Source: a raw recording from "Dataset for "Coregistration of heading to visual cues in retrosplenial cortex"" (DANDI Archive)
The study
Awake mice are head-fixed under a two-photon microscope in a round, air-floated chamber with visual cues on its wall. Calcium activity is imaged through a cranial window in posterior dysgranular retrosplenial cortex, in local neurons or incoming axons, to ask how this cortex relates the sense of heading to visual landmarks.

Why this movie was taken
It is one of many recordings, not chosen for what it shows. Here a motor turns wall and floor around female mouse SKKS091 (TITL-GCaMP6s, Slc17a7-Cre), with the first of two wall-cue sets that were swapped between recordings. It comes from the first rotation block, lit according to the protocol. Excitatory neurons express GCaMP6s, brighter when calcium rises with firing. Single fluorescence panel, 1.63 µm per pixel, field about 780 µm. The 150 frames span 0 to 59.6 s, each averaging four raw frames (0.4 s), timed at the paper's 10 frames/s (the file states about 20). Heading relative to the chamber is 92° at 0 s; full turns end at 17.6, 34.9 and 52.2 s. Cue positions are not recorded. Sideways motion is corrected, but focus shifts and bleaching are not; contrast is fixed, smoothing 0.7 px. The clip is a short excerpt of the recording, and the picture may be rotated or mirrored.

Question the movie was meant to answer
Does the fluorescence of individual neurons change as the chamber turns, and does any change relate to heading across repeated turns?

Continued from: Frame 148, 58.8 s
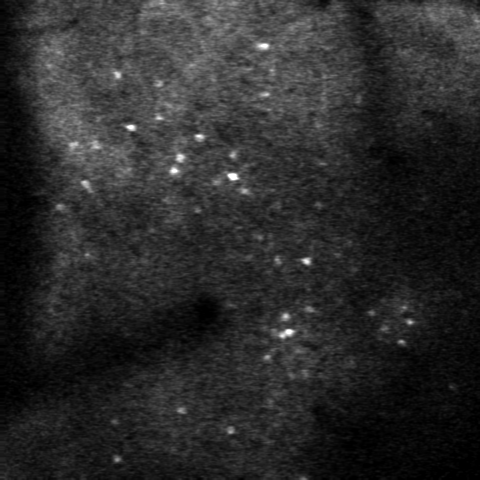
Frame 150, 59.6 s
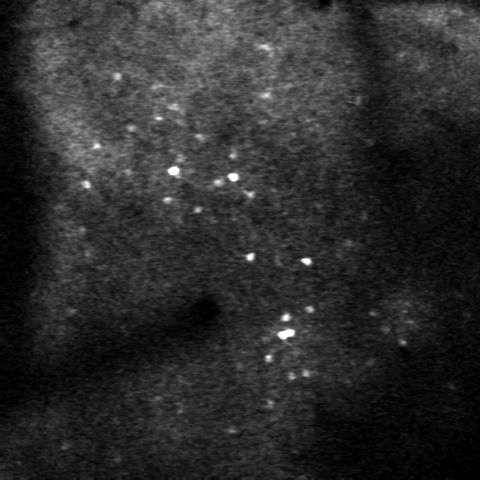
A second shared burst is probably building as the chamber turns about 17°. The haze is now roughly 15% brighter than before the latest movement, and by 59.2 s the tissue texture again matches the usual plane, so refocusing is unlikely to explain everything that follows. The left of the two brightest upper somata jumps in brightness by 59.2 s while the cell just above it fades. The steady mid-field soma's left neighbour climbs from nearly invisible at 58.8 s to fully bright by 59.6 s. It made a similar jump after the first movement, around 31.2 s, at an angle about 130° away, so it probably follows movement or arousal more than heading. Several other cells recruited then, including the one beside the second bright upper soma, brighten again now.

Bottom somata and much of the right-hand group fade meanwhile, as expected when cells of the displaced plane leave focus, so depth still contributes.

The dimmer member of the close pair matches its partner. It was also bright at this angle on the first turn, but faint on the second and third, so angle does not fix its activity. Across the excerpt, individual neurons clearly change fluorescence, but few repeat by angle.

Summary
Excitatory neurons of retrosplenial cortex report spiking here through GCaMP6s, which brightens as calcium enters and fades over a second or more. Only a sparse set stood out above the haze at most times, and its membership kept changing as the chamber turned. Between 4 and 9.6 s many cells wound down, and from about 11 s others were recruited; the third turn partly echoed this, with declines at 40–45 s and recruitment at 47–50 s. Neighbouring cells often rose and fell in opposite directions, so one shared signal cannot explain all the changes. A few somata stayed bright almost throughout.

Around 28.8–30.4 s, and again around 57.6–58.4 s, familiar neurons vanished and returned together, too fast for indicator decay. The cortex probably moved in depth. Each movement was followed by a rise in shared activity once the tissue texture had returned: after the first, the haze reached about 40% above its earlier level at 31.2 s and decayed over 2–3 s, and the number of clearly lit cells roughly tripled; after the second, the haze was about 15% up and still rising when the movie ended.

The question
The movie answers this partly. Individual neurons clearly change fluorescence: the dimmer member of the close pair is faint at 0.0 s, bright at 16.0 s and nearly absent at 38.8 s, while its partner persists. No heading relation is established. That dimmer cell was bright late in all three turns (14.4, 32.0, and more weakly 49.2–50.0 s), but its activity at other angles varied. The steady mid-field soma's left neighbour was bright early and declined within about 45° on three turns, but stayed dark at 52–56.4 s, at the same early-turn angles and in a stable plane, then lit after the movement at 59.6 s. The neuron below the brightest upper cell stepped up within about 35° of the same angle three times, though it also fired elsewhere. With over a hundred sites, a few such coincidences are expected by chance. In another recording of this mouse with the chamber still, neurons also brightened for seconds and a shared burst recruited several cells, so rotation is not needed for such changes. About 3.4 turns cannot separate heading, visual cues and slow spontaneous cycles.

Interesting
1. Much the same neurons gained brightness after both movements, although the chamber angles differed by about 130° (changes across cells correlate at r = 0.68); many were also bright in the first seconds. They may share input linked to movement or arousal. A repeatable small depth offset after each movement is the main alternative, though the left neighbour was equally bright in the undisturbed plane. I am moderately confident. Body and pupil cameras with many more movements would test it.

2. Around 31.2 s, more upper-left neurons and thin processes were bright than at 16.0 or 38.8 s, and several faded one after another by 37 s. The haze rose with them and the tissue texture matched the earlier plane, so I favour true recruitment after the movement, with depth change accounting mainly for the cells seen at 29.2–30.4 s. Axial shifts of several micrometres are known in awake two-photon imaging (PMC7318612). A calcium-insensitive red marker or volumetric imaging would tell these apart.

3. A few somata stay bright outside the movement episodes while immediate neighbours fluctuate. They may fire tonically, hold high resting calcium or overexpress GCaMP6s. The persistence is clear, but its cause is unknown. Unsaturated traces, checks for nuclear indicator filling and targeted electrical recording would distinguish these.

